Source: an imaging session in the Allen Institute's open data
# Equal glutamate, unequal firing: the inputs and output of one visual cortex neuron

A pattern of stripes drifts across a screen, and glutamate rises on the dendrites of a neuron in a mouse's visual cortex. The same stripes drift the opposite way, and glutamate rises by almost the same amount. For one motion the cell fires on about a third of presentations, in time with the passing stripes. For the other it is nearly silent.

This session watched 199 sites of glutamate release on that neuron, together with the calcium in its cell body. The summed input peaks at the stimulus that drives the cell best. It fails to predict which of two runners-up the cell will answer, or at what point in the stripe cycle. The recording also hints at wiring: at least nine pairs of sites, some on opposite sides of the cell, release together as if fed by one axon.

## The cell and the experiment

The neuron lies about 190 µm below the surface of primary visual cortex, in layer 2/3, in a three-month-old male wild-type mouse. Its shape suggests a pyramidal cell. Such cells collect thousands of excitatory synapses from their neighbours, from layer 4 and from more distant sources, and turn them into sparse, selective firing.

The cell carried two sensors. A green one, iGluSnFR4f, reports glutamate arriving at its surface; in other work it resolves release at single synapses (Nature Methods, 2025, PMC12904790). A red one reports calcium in the cell body, a stand-in for spikes that probably misses many single ones. The green signal shows what axons deliver. It does not show how much current a synapse passes, and it is blind to inhibition.

Two planes were imaged at once, roughly 100 times a second or faster. The sites lay on six dendrites near the cell body, 17 to 109 µm along the branch. Sixteen could not be assigned to the traced tree, and leaving them out barely changes the summed tuning.

For 24 minutes the head-fixed mouse viewed gratings drifting in eight directions, plus a blank, 50 times each (46 in the cell body's plane). Each lasted two seconds, with two stripe cycles per second and a one-second pause. There was no task. Average glutamate began to rise about 30 ms after a grating appeared and peaked at 125 ms, and the blank produced no such onset. Response sizes below are changes in fluorescence, as a percentage of baseline, with calcium taken relative to the green signal to cancel movement.

## What the cell receives and what it sends

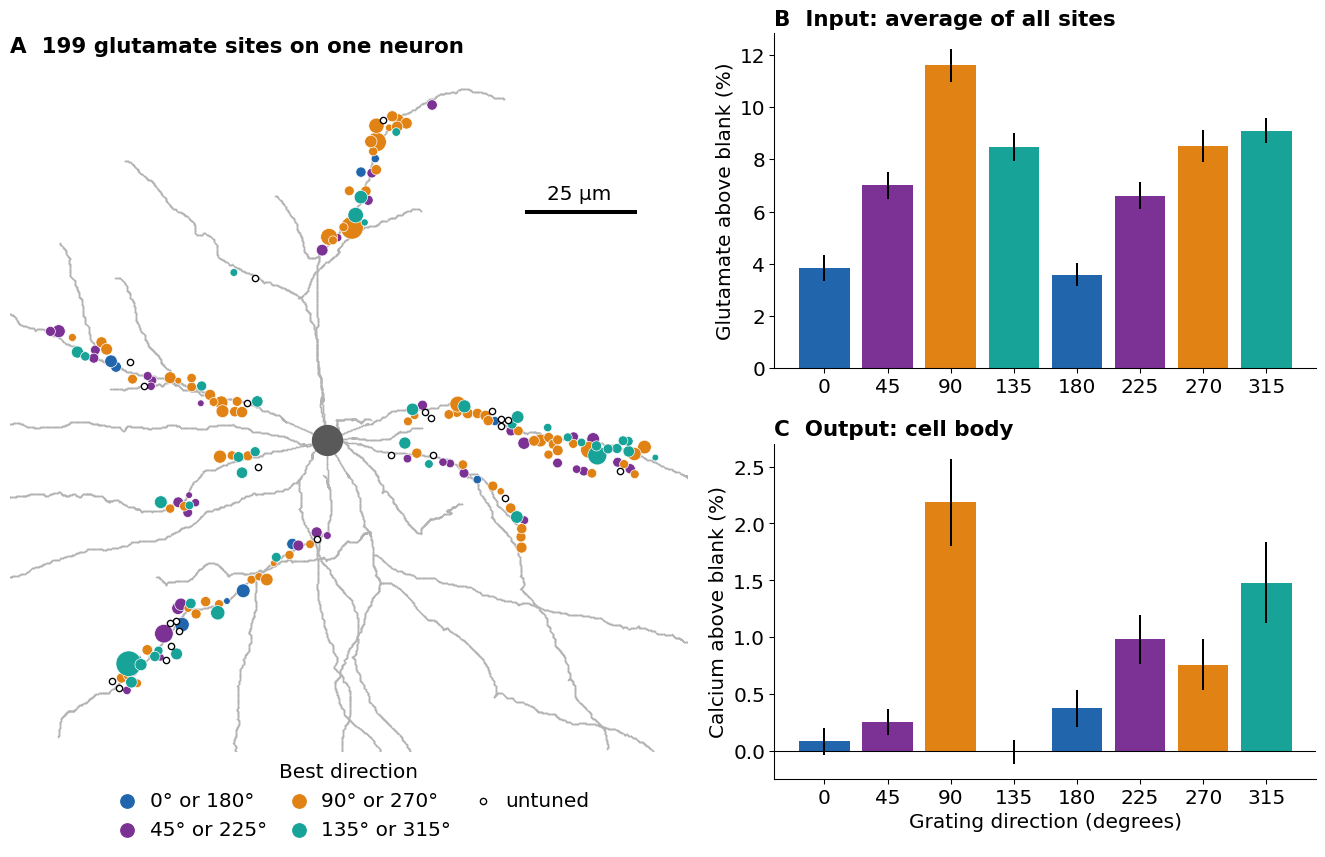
### 1. A mixed set of inputs leans toward the cell's favourite direction

Of the 199 sites, 175 (88%) distinguished between directions more than shuffled trials would allow, although only about a third reliably told a motion from its reverse. Every direction was the favourite of some sites (panel A above; opposite directions share a colour, and larger dots mark larger responses). The shares were uneven: 59 sites, a third of the tuned ones, preferred 90°, whereas only 11 preferred either 0° or 180°.

Averaged over all sites, glutamate rose 11.6% above the blank at 90° and less than 4% at 0° and 180° (panel B; error bars are standard errors). The cell body also preferred 90°, though only marginally over 315° (panel C). It was a sparing responder, with 119 detectable calcium events in about 19 usable minutes. Even the best direction drew one on only 21 of 46 presentations, against 3 of 45 for the blank.

The bias was spread across the tree. All six dendrites received least at 0° and 180°, and four received most at 90°. Yet sites 3 to 10 µm apart on a branch were no more alike in tuning than randomly placed ones, with a correlation of 0.20 against 0.21. Only neighbours within about 3 µm clearly resembled each other, and at that range shared light or spreading glutamate could be the cause.

Sharp, local release events averaged 0.31 per second per site at 90°, 0.20 at 180° and 0.16 during blanks. They were only 7% rarer at 315° than at 90°, however, and that narrow lead rests on three sites described below. About two thirds of the advantage of 90° over 0° and 180° persisted between these events, in a smooth signal that may include glutamate from synapses on other cells. One cell cannot tell us whether it selected its inputs or whether the surrounding cortex shares the same leaning.

The likely mechanism is the familiar one: a modest excess of inputs favours one stimulus, and the spike threshold sharpens that excess. A bias spread over many branches fits the finding that such cells largely keep their orientation tuning when one or two dendrites are cut away (Park and colleagues, 2019, PMC6879601).

### 2. Opposite motions deliver equal glutamate but different output

The sharpest mismatch came at 135° and 315°, the same stripes moving opposite ways. They raised average glutamate by 8.5% and 9.1%, a difference within the noise. The 20 most strongly tuned sites did not separate them as a group, and neither did the overall rate of sharp release events.

The cell body separated them plainly. Its calcium rose 1.5% at 315° and 0.0% at 135° (p < 0.001), and it produced 23 events against 3. The gap was 1.9 percentage points in the first half of the session and a marginal 0.8 in the second, when events were scarce. Meanwhile the 225° grating delivered less glutamate than 135°, only 6.6%, and drew 16 events. Across the eight directions, input and output correlated at 0.72, but no single threshold on the summed input can put those three directions in the right order.

The inputs did differ in subtler ways. Individual sites pulsed more deeply with the stripes at 315°, by 8.0% on average against 5.6%. More sites also had 315° as their favourite, 26 against 15, though chance could give that margin. A cell that weights certain synapses heavily, or whose branches amplify brief local peaks, could exploit such differences. Inhibition might instead be stronger at 135°, or the deciding synapses might lie on dendrites that were not imaged. All of these are guesses. What the session shows is that an unweighted sum of about 200 nearby inputs is not enough to predict this cell's direction preferences.

## Timing

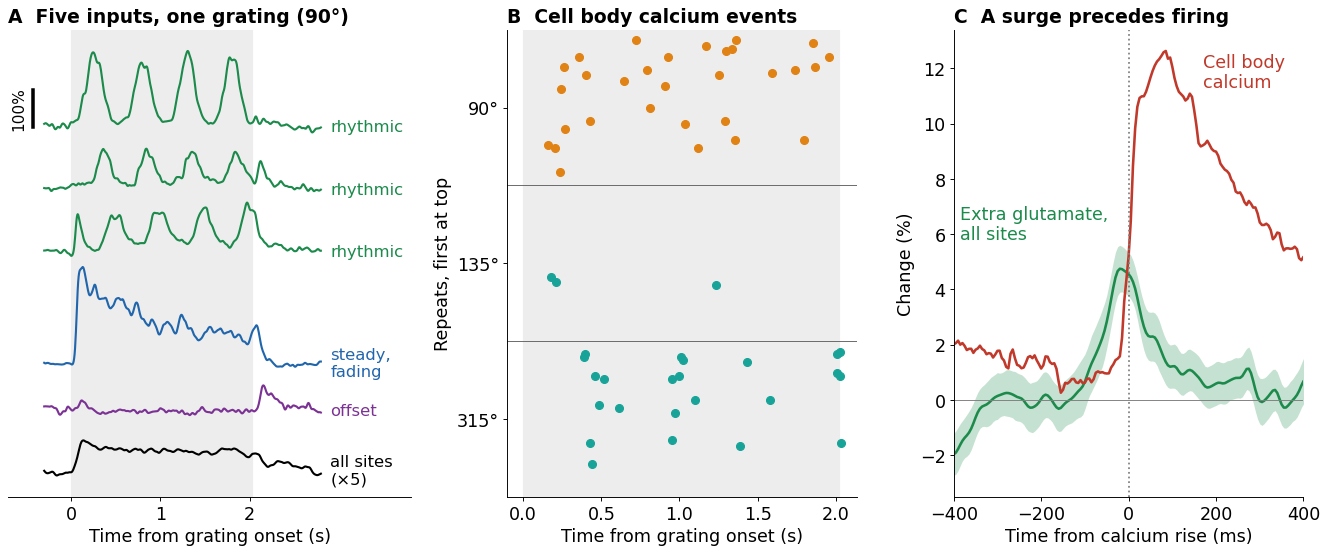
### 3. The inputs keep time with the stripes, and their rhythms mostly cancel

Nearly every site, 194 of 199, followed the stripe cycle for at least one direction. The same test found no rhythmic site during blanks, and 193 remained rhythmic once the signal common to all sites was removed. A few sites swung from baseline to more than double their resting brightness on each cycle (panel A above). Others released almost steadily. These extremes resemble the classical simple and complex cells of visual cortex, here converging on one neuron.

Different sites peaked at different moments, probably because their source cells view different patches of the screen or prefer opposite contrasts. At 90° the rhythm averaged 6.1% at single sites but only 0.8% in the pooled signal, about what random timing would leave. The cell's favourite direction therefore does not win by bringing these inputs into step. The other directions kept a larger ripple of 1 to 2%, mostly more than random timing predicts.

The cell body nevertheless kept time, most strikingly at 315° (panel B). All 23 events fell within the same half of the stripe cycle, near 0.5, 1.0, 1.5 and 2.0 seconds. The small ripple in pooled glutamate peaked about 240 ms earlier, so the cell fired near its trough. That ripple differed in timing between the two planes and may not represent the whole tree. Even so, the sampled sum does not explain the beat. A few powerful synapses, or a rhythmic lull in inhibition, could.

A small group of inputs kept a different kind of time. About a dozen sites released a clear burst of glutamate when the grating vanished. The three strongest gave little sustained response to gratings, then jumped by 67 to 107% about 100 ms after the offset, and they responded whichever way the stripes had moved. A handful of sites were suppressed by gratings overall. Source cells rebounding from inhibition would be one explanation for the offset bursts.

### 4. Firing usually follows a brief surge across the imaged dendrites

The stimulus sets the odds of firing, but a fluctuation often seems to pick the moment. In the 50 ms before a calcium event, glutamate stood 4.2% above its usual level for that stimulus at that instant (panel C; 110 events). This is more than a third of the whole response to the best grating. The surge lasted a little over 100 ms and peaked about 20 ms before the calcium rise, a lead too short to measure precisely with this sensor.

The surge was widespread. It appeared in both imaging planes and on all six dendrites, and 79% of sites leaned upward. Leakage of the calcium signal into the glutamate signal is an unlikely cause, because the surge began first and had largely faded while calcium was still high. The cell body's green signal stayed flat, which argues against movement.

The link was loose, however. Glutamate was above expectation before 72% of events, not all. Of the 136 largest peaks in pooled glutamate during gratings, only 13 came with a detected event, where chance would give 3. Probably the surrounding network briefly becomes more active as a whole, and the cell fires on those occasions when inhibition does not keep pace. Missed spikes will also weaken the apparent link.

The rhythmic events at 315° were an exception. No surge preceded them (−0.3%, standard error 1.3), against nearly 6% for the other events. Here too, something outside the sum seems to drive the cell.

## Where the inputs come from

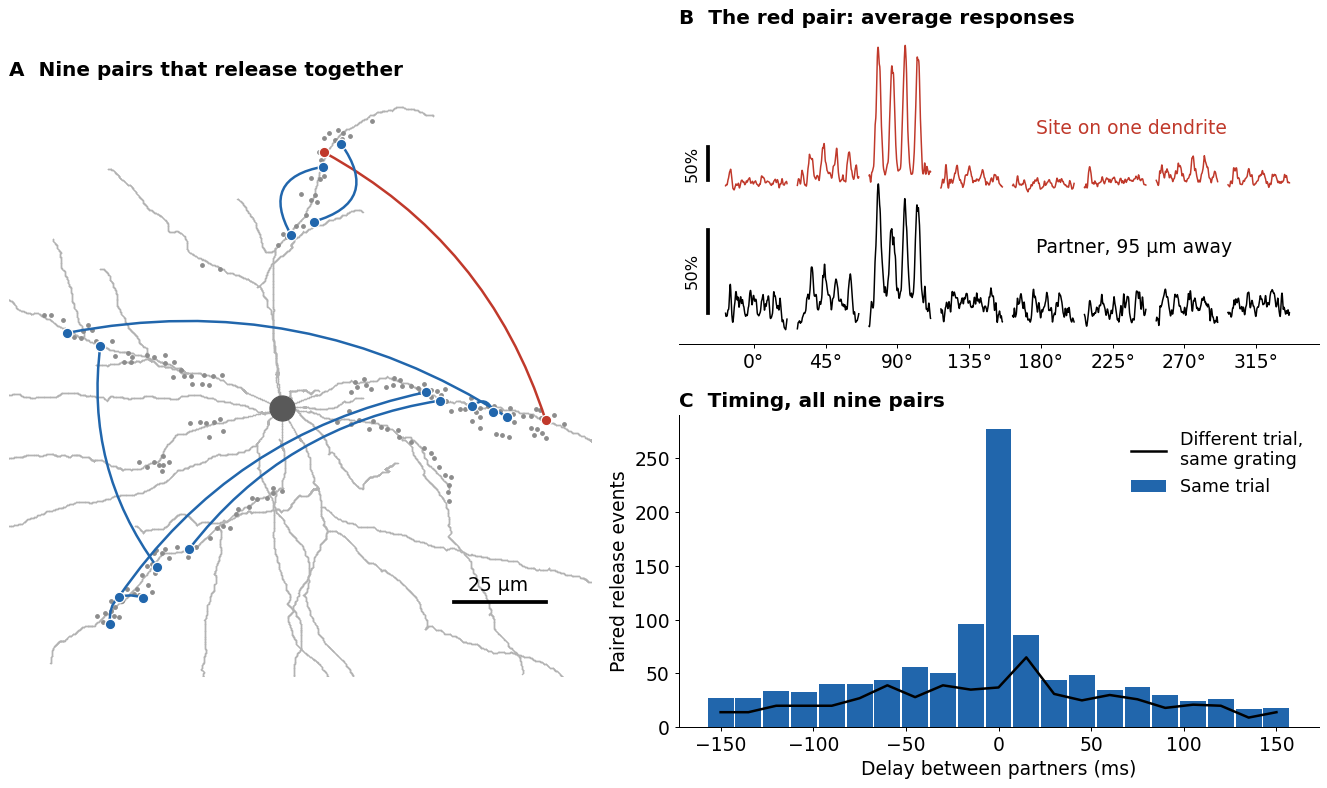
### 5. Some axons appear to contact the cell twice

Among roughly 19,000 pairs of sites more than 5 µm apart, nine passed a strict test of synchrony. Their sharp release events coincided within 10 ms between 2.5 and 25 times more often than the stimulus or slower shared fluctuations would predict (panels A and C above). No pair passed when trials were mismatched. Each of the nine showed the excess in both halves of the session. Together they also coincided during blanks, at least five times more often than expected.

Partners tended to tell the same story about the stimulus. Their average response time courses correlated at a median of 0.68, against 0.13 for pairs in general, and one pair joined two of the three strongest offset sites. Four pairs shared a dendrite, 6 to 22 µm apart. Five joined different dendrites, 62 to 121 µm apart.

One pair is especially telling (panel B). Its two sites lie 95 µm apart, yet both pulse four times for the 90° grating and give little for the reverse motion. A third site, 4 µm from one of them, does the same. These three make up 1.5% of the sample but supply about a quarter of the summed input's advantage for 90° over 270°. A single presynaptic neuron may thus contribute a noticeable part of the direction bias seen here.

The simplest reading is that one axon branches and makes two or three synapses. One spot seen twice, or an optical echo, would give scaled copies of every event. Instead each partner often released while the other showed nothing, typically on about a third of its events. That is expected if two terminals receive the same spike and each releases by chance, or if a site also picks up a second synapse.

Electron microscopy of mouse visual cortex offers a comparison. At least 11% of connections between layer 2/3 pyramidal cells had more than one synapse, and twin synapses lay a median of 46.5 µm apart (eLife, 2022, PMC9704804). The median here was 62 µm. Still, no axon was traced in this session, and two tightly synchronised source cells could mimic one. Nor is nine a census: counting smaller release events admits about two dozen pairs.

### 6. Without a stimulus, the inputs still rise and fall together

The dendrites were not quiet during blanks. Sharp release events continued at about half their rate during the best grating. Within a blank, pooled glutamate wandered from one tenth of a second to the next with a standard deviation of 5.6%, and the two imaging planes wandered together, correlating at 0.76. Gratings left this restlessness almost unchanged, at 5.8%. They lifted the level around which it played.

Any two distant sites were only weakly coupled, with an average correlation of 0.08. The pattern of coupling was consistent, though. Pairs that fluctuated together during blanks also did so during gratings, the two patterns correlating at 0.48. Similar direction tuning was a poor guide to that coupling, at 0.11. Allowing for how strongly each site followed the crowd lowered these figures to about 0.3 and 0.03.

In these short blanks, spontaneous input therefore looks mainly like a shared rise and fall of cortical activity, with little relation to direction tuning. A weak influence common to many synapses survives summation while their private noise averages away, which would explain surges of the size that precede firing. Changes in arousal or small movements of the brain could contribute to the shared signal.

## How much the inputs carry, and how well it lasts

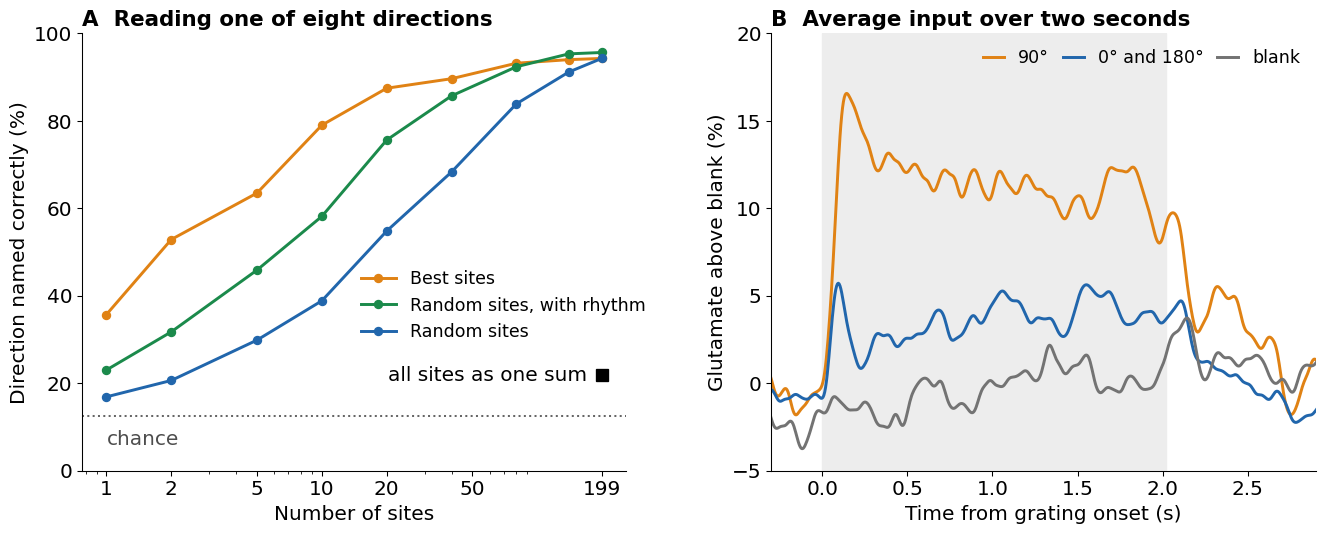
### 7. A few dozen inputs identify the direction far better than their sum

From a single presentation, the pattern across all sites identified the direction on 94% of held-out trials, where chance is 12.5% (panel A above). Twenty random sites gave 55% and eighty gave 84%. The ten most informative, chosen on separate trials, gave 79%. Rhythm carried information of its own: adding the depth and timing of each site's pulses lifted twenty random sites to 76%. The information arrived quickly, with 44% correct from the first 100 ms and 84% from the first half second.

Collapsed into one sum, the same sites gave only 22%, and the cell body's calcium gave 20%. Each dendrite alone supported 39 to 75%. The neuron thus receives enough to tell all eight motions apart and passes on a narrow, occasional report. This follows from pooling diverse inputs into one output, although the faint calcium signal probably understates what the spikes carry.

### 8. Input tuning softens over seconds but holds across the session

The average input over all directions barely fell, from 7.9% in the first half second to 7.3% in the last, although an upward creep during blanks may hide some adaptation. Its selectivity clearly faded (panel B). The advantage of 90° over 0° and 180° shrank from 10.5 to 6.1 percentage points (p = 0.001). Against the blank at the same moment, the strong response lost about a quarter of its size while the weak ones stayed near 4%. Among 81 strongly tuned sites, only 7 reliably weakened during their favourite grating and 3 strengthened. Adaptation of the most active source cells, or depletion at their terminals, could produce the decline.

Over the 24 minutes the average grating response showed no trend. A readout learned from the first 20 repeats still identified 89% of directions in the last ten. The cell body had one remarkable moment: the very first 90° grating raised its calcium by 34%, some fifteen times the later average, although glutamate on that trial ranked only eighth of 50. Novelty is a tempting explanation, but this was one trial, and a large event also occurred before any grating was shown. That trial is left out of the calcium averages above. Afterwards the response at 90° averaged about 2%, with no clear trend. Detected events grew rarer, but the red signal also faded by about 70%, so this need not mean less firing.

## How far this goes

These are the near dendrites of one neuron in one mouse, and the sites were found by their activity, so quiet synapses are under-represented. Running and pupil size were not available, which leaves arousal untested. About a tenth of the recording was discarded as possible movement, mostly in the pauses after gratings. Presentations with no such gaps gave the same peak at 90°, a similar near tie between 135° and 315°, and the same strong offset responses. The green signal at the cell body did not rise with the gratings, which argues against stray screen light.

Within those limits, the glutamate reaching this cell matches its favourite direction and anticipates part of its moment-to-moment firing. Its choice between 135° and 315°, and its rhythm, depend on something the sum leaves out.

